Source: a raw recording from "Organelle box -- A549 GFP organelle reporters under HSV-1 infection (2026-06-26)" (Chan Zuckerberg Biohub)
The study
Live A549 human lung adenocarcinoma cells, each well carrying one GFP-tagged organelle marker, are left uninfected or given mCherry-tagged herpes simplex virus 1 (HSV-1) at MOI 3 and imaged on a spinning-disk confocal.

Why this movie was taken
It is one of 32 infected fields with this marker (wells B2, C2); 9 uninfected fields (well A2) are the control. This field is from well B2. Top left: GFP-tagged H2BC21, a chromatin marker, maximum projection that may not span the cells' whole depth. Top right: label-free phase, one plane. Bottom left: the virus's mCherry, which fills infected cells, one plane. Bottom right: Hoechst (DNA), one plane. There are 7 frames, at 0, 3, 6, 9, 12, 15 and 18 h after virus was added; 0.352 µm per pixel. Cells can move, divide or detach unseen between frames. Fluorescence is shown with gamma 0.7 and fixed contrast, so the brightest parts can saturate; bleaching, drift and focus are uncorrected. The field was not chosen for what it shows and may be uneventful; fields of one well may overlap.

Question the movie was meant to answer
Do chromatin, DNA staining, cell shape or the viral mCherry signal change over 18 h after virus is added, and if so when and in which cells?

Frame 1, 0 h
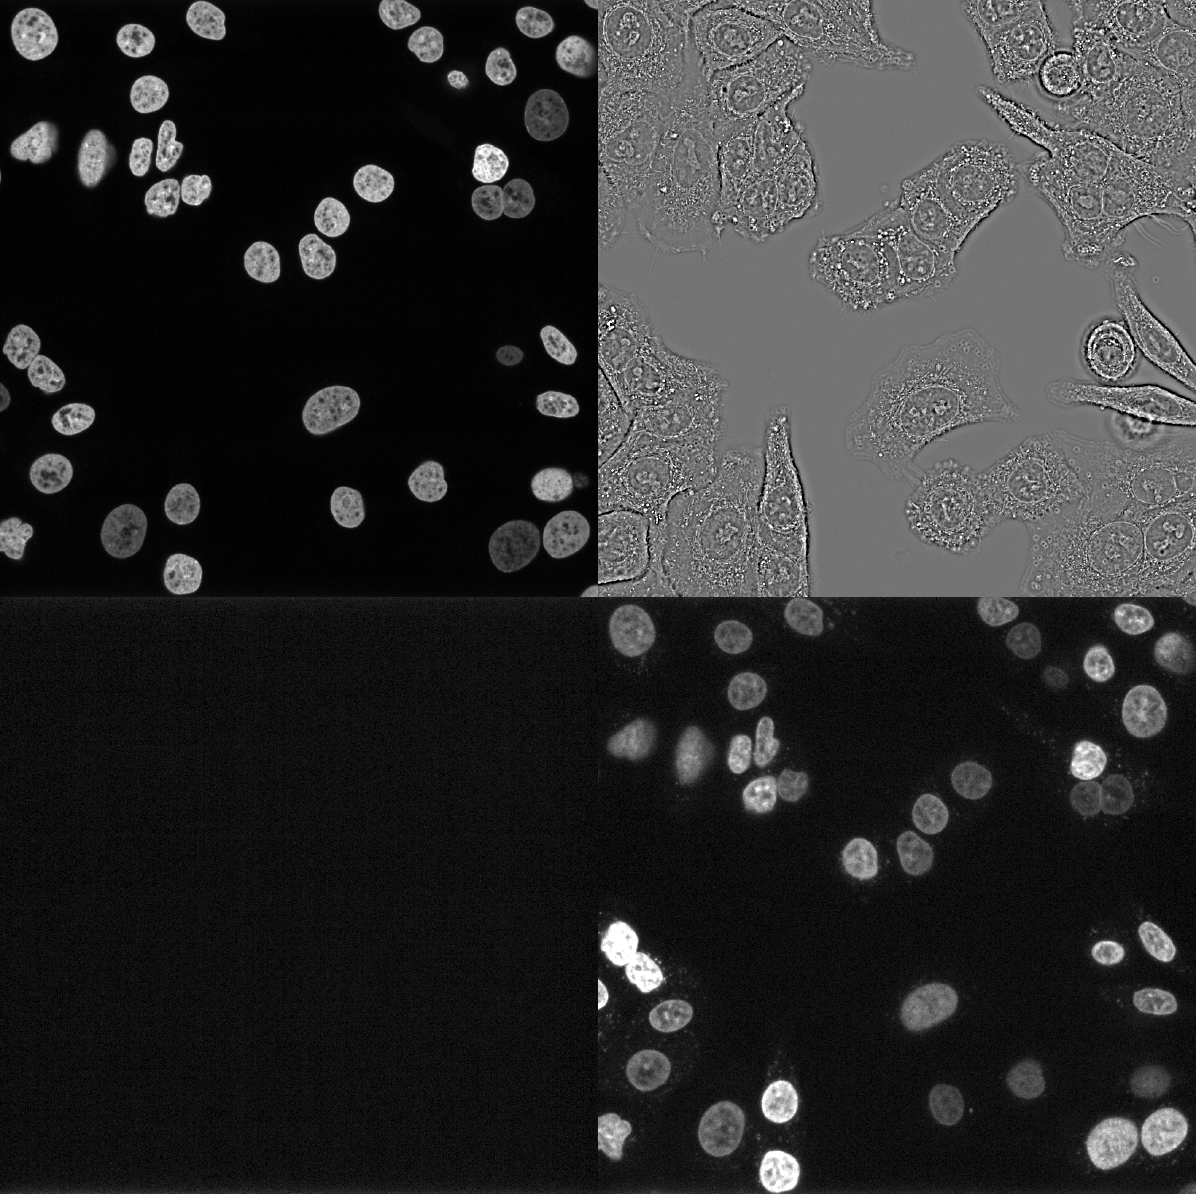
These A549 cells are at the baseline of infection: virus has just been added, but the mCherry panel holds only background, so no cell is yet making detectable viral reporter. That is expected, because HSV-1 must first fuse with the cell, send its capsid along microtubules to a nuclear pore and inject its DNA before its genes can be transcribed. In other work, the viral genomes then build replication compartments that enlarge and push host chromatin toward the nuclear rim. H2BC21, a histone packed into nucleosomes, should reveal such a rearrangement, Hoechst gives a second view of DNA, and mCherry tells which cells express viral genes.

For now chromatin fills most nuclei as a fine mesh interrupted by dark holes, many of them probably nucleoli, which phase also shows. H2B and Hoechst brightness vary independently between cells; some nuclei dim in H2B stain strongly, probably reflecting uneven tag expression and dye uptake, so each cell is best compared with itself. Most cells are spread in epithelial islands with thin margins, alongside a few spindle-shaped ones. Two rounded cells contain small, compact nuclei without an obvious mitotic plate; they may be dying or poorly attached, and this early the virus is an unlikely cause.

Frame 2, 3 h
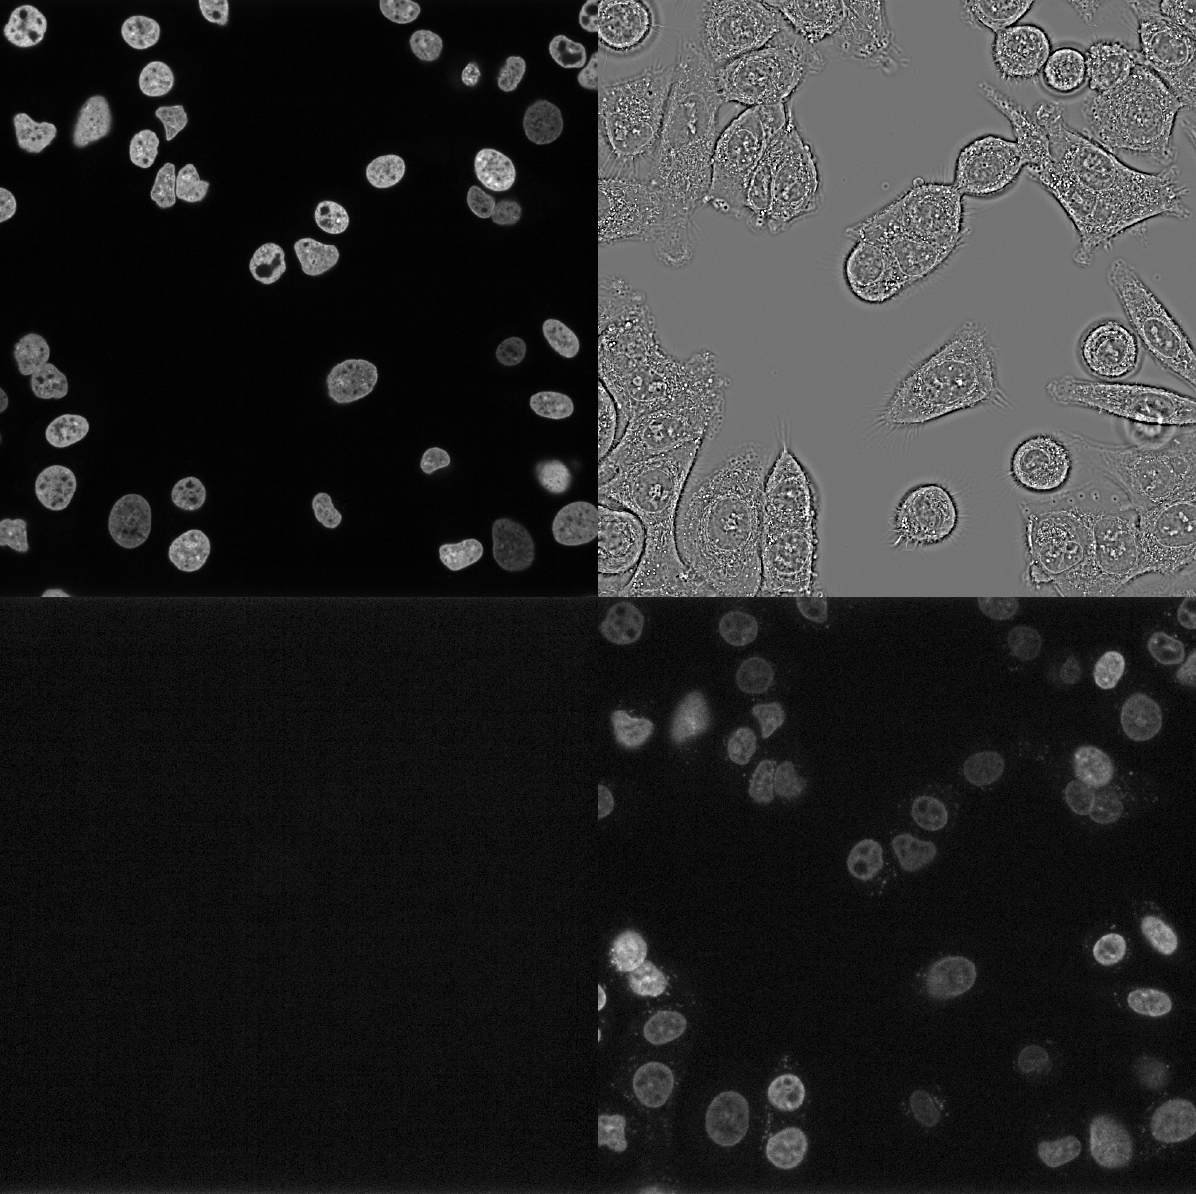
Infection is now starting in a few cells: mCherry is barely above background in the lower and upper cells of the central cluster, the upper cell of the lower-left spindle pair and a rounded cell at the upper-left corner. In several of these nuclei, chromatin surrounds larger, smoother cavities. The clearest is in the lower cluster cell, where a finely meshed nucleus has gained one large lobed void, and its Hoechst signal is also low there. That reporter and cavities coincide favours early viral replication compartments, though enlarged or fused nucleoli would look similar.

Other cells are losing adhesion. Two spread neighbours low in the field have rounded up without detectable mCherry, one ringed by retraction fibres. Their nuclei have become smaller and indented without condensing into chromosomes, which argues against mitosis. The large isolated cell has also pulled in its broad lamella, while many island cells remain spread. Uninfected fields stay mostly spread over the same interval, so an early effect of the virus on cytoskeleton and adhesions is likelier than handling stress alone. Hoechst falls to about half in matched nuclei but only by about a fifth in two uninfected fields; bleaching, dye loss and focus shifts as cells round are likelier than DNA loss.

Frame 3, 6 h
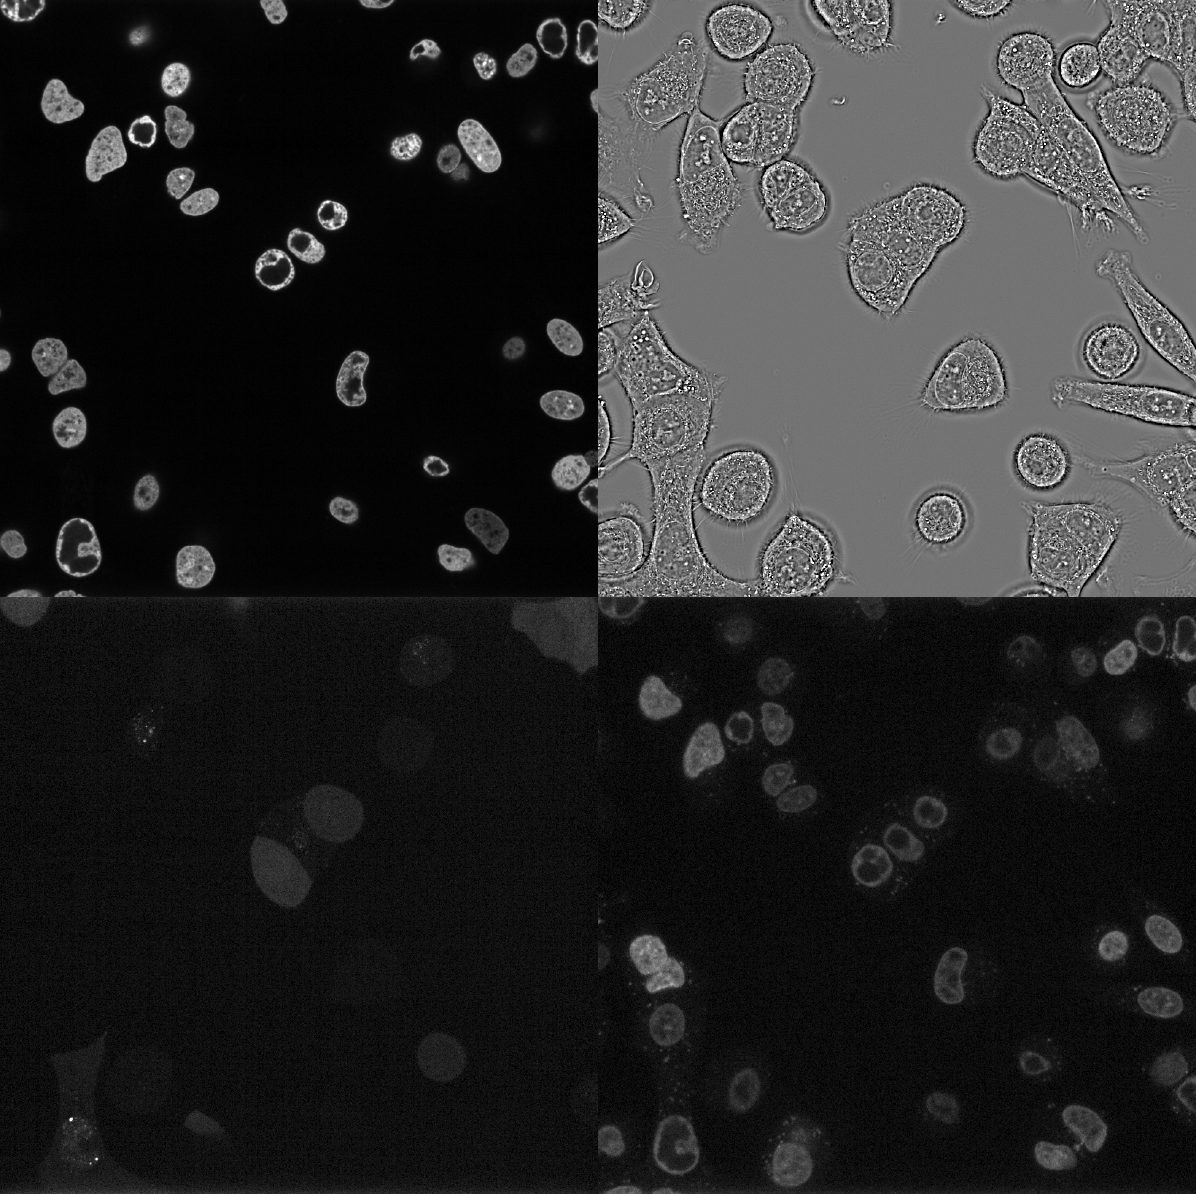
Infection has now become plain in a subset of cells, and their nuclei are being reorganised as viral gene expression rises. mCherry fills two of the three cells in the central cluster, the same two that showed a trace of it at 3 h. In the lower one the lobed void has expanded and pressed H2BC21 into a bright, thin rim. Hoechst is low there too, so host DNA is displaced along with its histones. This strengthens the replication-compartment reading over enlarged nucleoli, although no viral DNA or replication protein is labelled.

Cells progress at different rates, probably because of differences in viral dose and entry time. The third cluster cell and the large isolated cell have clear cavities but only faint mCherry, so chromatin displacement can precede strong reporter signal. Several nuclei on the left and in the spindle cells keep their mesh without mCherry.

Rounding tracks infection imperfectly: of the two cells rounded by 3 h, one now has mCherry and a chromatin ring and the other neither, while an mCherry-positive cell at lower left remains spread.

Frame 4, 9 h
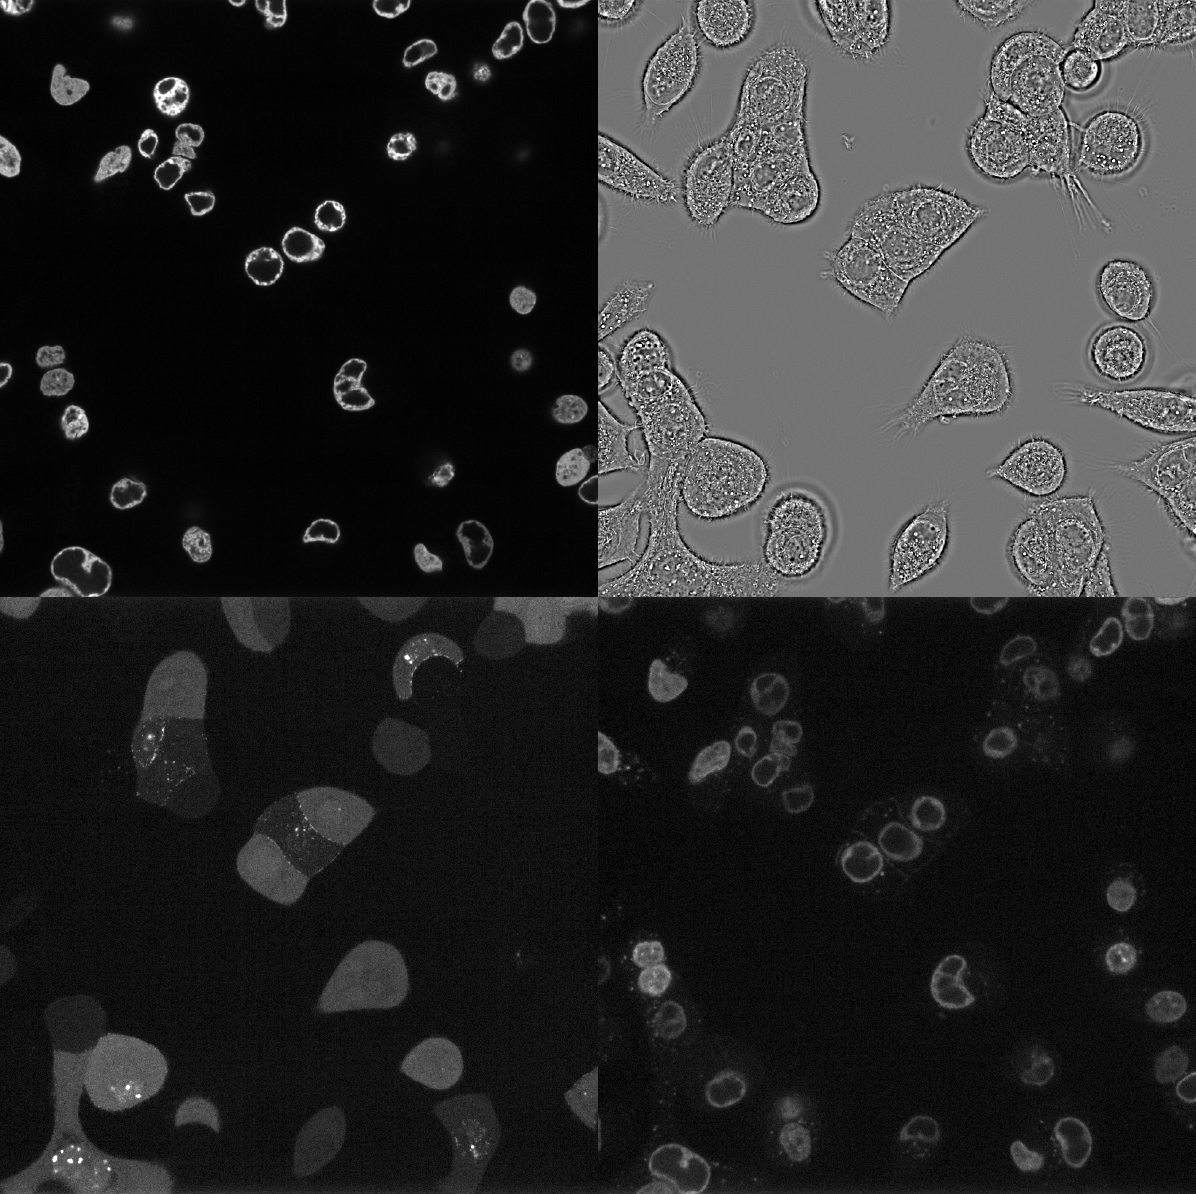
Infection has spread through much of the visible population in a second, later wave: many more cells now contain mCherry, and several nuclei meshed at 6 h have H2BC21 driven into thin rims. Hoechst follows the same rims, so host chromatin is still being displaced, probably by growing replication compartments. The large isolated cell, which had cavities but little mCherry at 6 h, now fills with reporter, supporting chromatin displacement before strong signal. The middle cell of the central cluster remains an exception: it has a complete rim but weak mCherry, mostly puncta, perhaps reporter in lysosomes.

Susceptibility or timing still varies locally, since the paired nuclei at left and a compact nucleus beside a newly rimmed one at lower right keep their mesh without clear mCherry.

Rounding is reversible: the rounded cell lacking both signs at 6 h appears to have re-spread into a spindle as it gained both. Conversely, a right-hand spindle cell seems to have rounded without detectable mCherry, so shape alone is a poor marker of infection.

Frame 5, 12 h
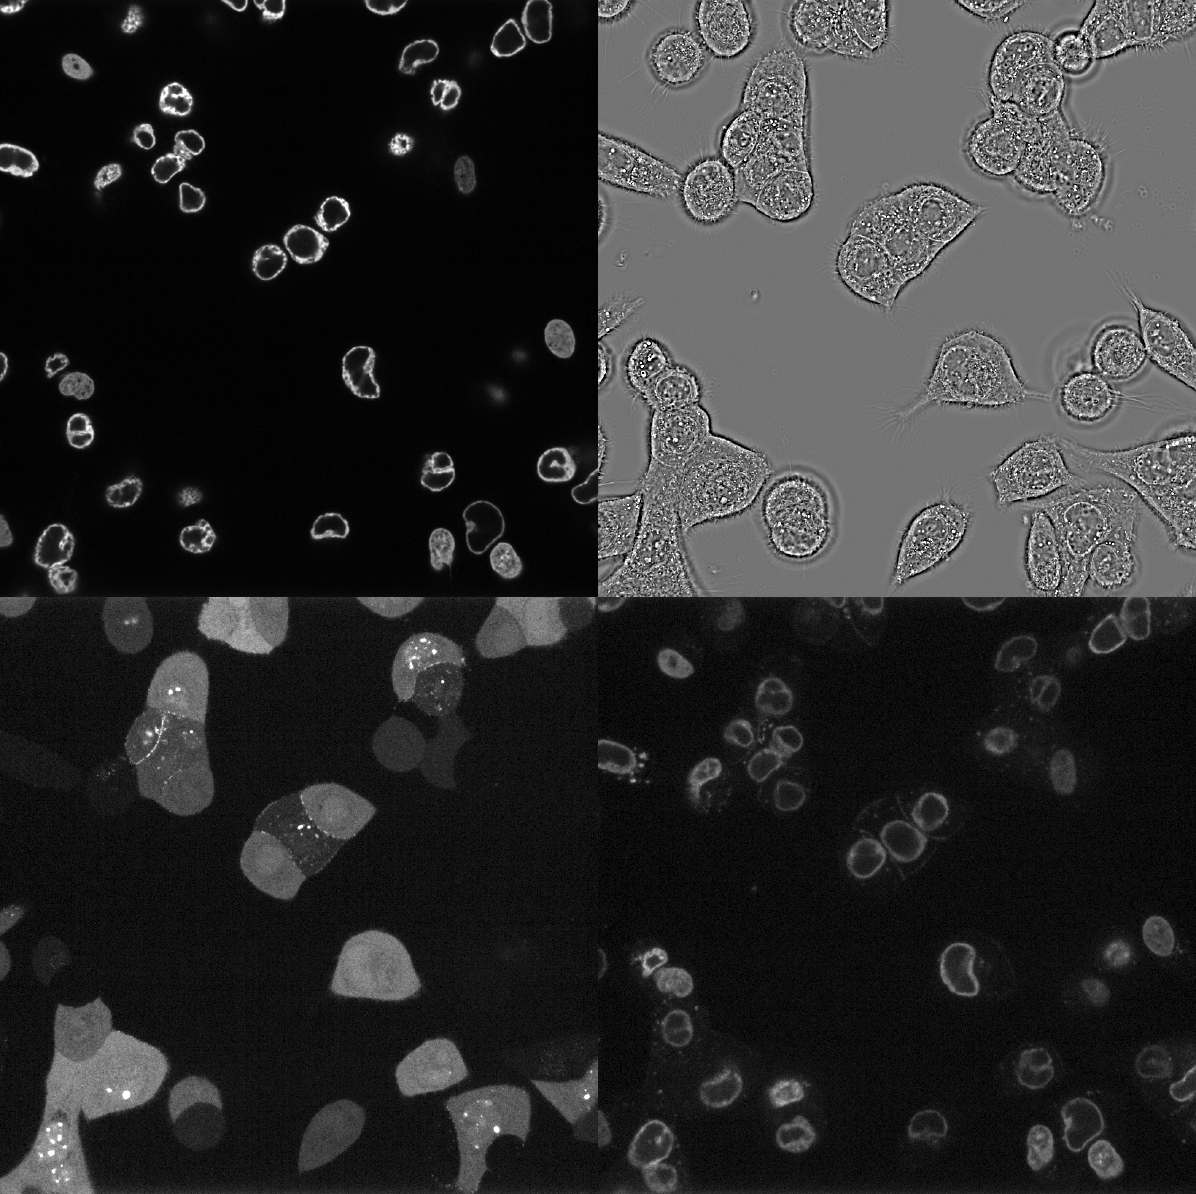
Viral expression is still rising in infected cells while later cells enter the chromatin-displacement stage. The large isolated cell contains more mCherry, and the chromatin bridge dividing its nuclear cavities has disappeared, leaving H2BC21 and Hoechst around one broad void. Neighbouring replication compartments have probably merged. In the outer cells of the central cluster, mCherry is now visibly brighter over the nucleus, by about a quarter over the cytoplasm, an excess already measurable at 9 h.

The left-edge spindle cell's nucleus has changed from mesh to rim while mCherry is only faint, again showing that displacement can precede strong expression. The paired nuclei at left have diverged: the upper one has shrunk around a cavity as mCherry appeared, while the lower one keeps its mesh without clear signal. Two meshed nuclei at lower right also lack clear mCherry beside an infected, rimmed neighbour, so close contact has not synchronised infection.

On the right, the cell rounded at 9 h appears to have re-spread as its spindle neighbour rounded, both without clear mCherry, so shape still changes independently of reporter. Bright puncta have increased in several infected cells and line some borders; they may be endolysosomal reporter, and mCherry alone cannot identify virions. Most infected cells remain attached, with no widespread lysis.

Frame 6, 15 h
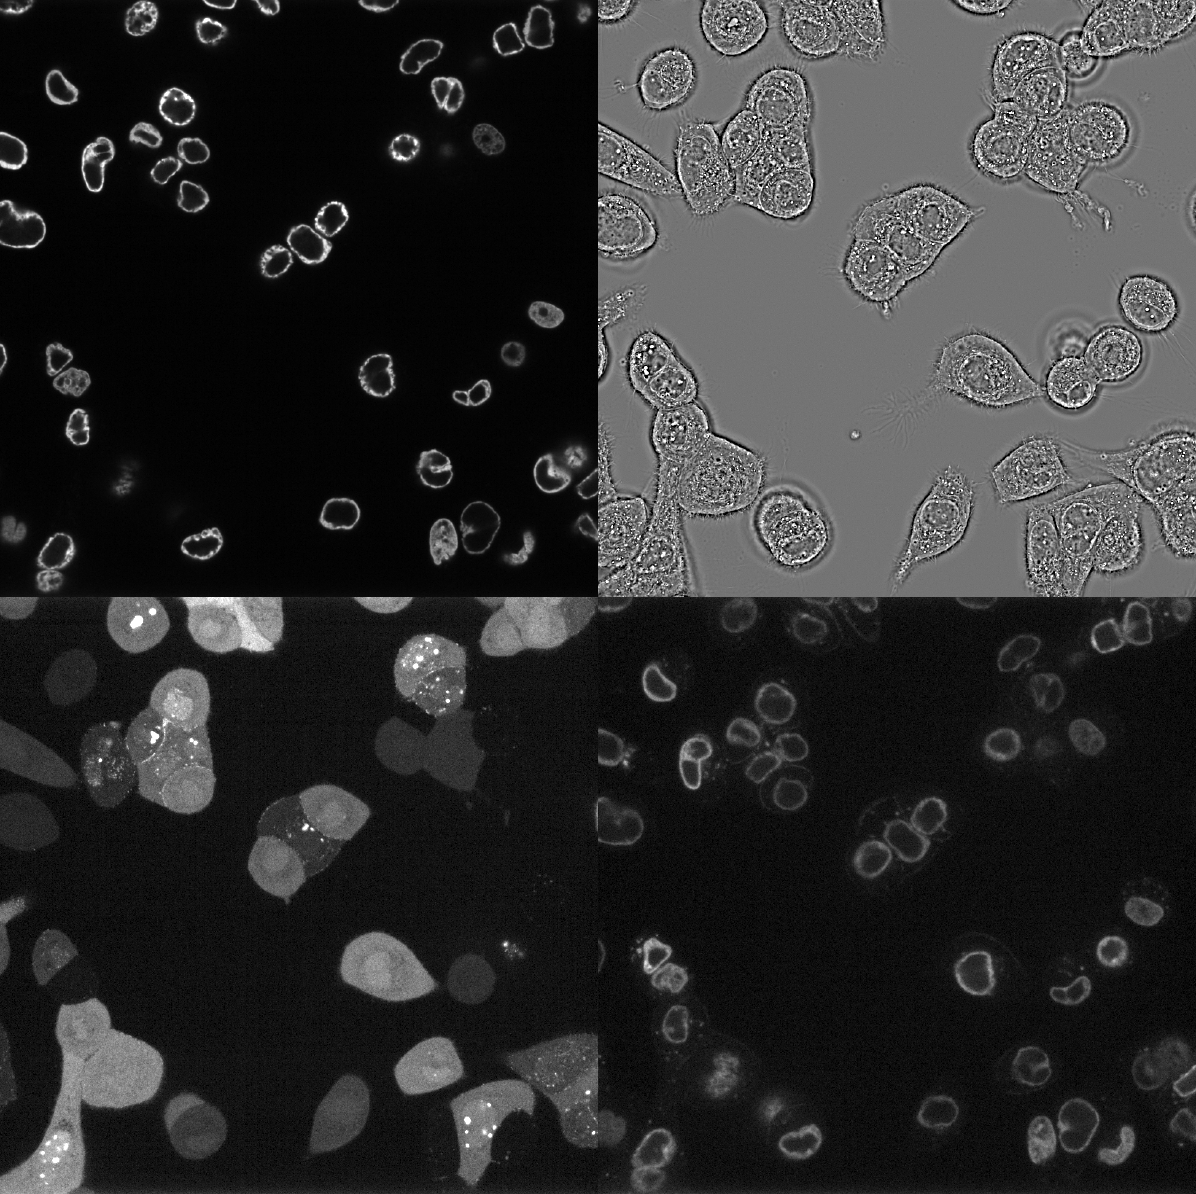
Late infection now shows in where the reporter sits as well as how much there is. In the top cell of the upper-left cluster, mCherry over the nucleus, mostly inside the H2BC21 rim, has risen to about one and a half times the cytoplasmic level. The outer cells of the central cluster and the large isolated cell keep a smaller nuclear excess, little changed since 9 h. Free mCherry may fill the chromatin-cleared, organelle-free interior more densely than the cytoplasm. Retention there or a leakier envelope is also possible, but the rims remain largely continuous. The isolated cell's nucleus has become rounder as its margins withdrew.

Later cells are still joining: the upper-left nucleus meshed at 12 h is now a bean-shaped rim with faint mCherry. On the right, the spindle cell that rounded by 12 h now has a two-lobed rim and mCherry. At lower right, one of the two meshed nuclei has become a crescent without clear mCherry, while its neighbour keeps its mesh. The lower nucleus of the left pair is coarsening around cavities as very faint reporter appears in its cell, so their order is not resolved.

The other right-hand cell has rounded again with its mesh intact and no clear mCherry, so rounding remains nonspecific.

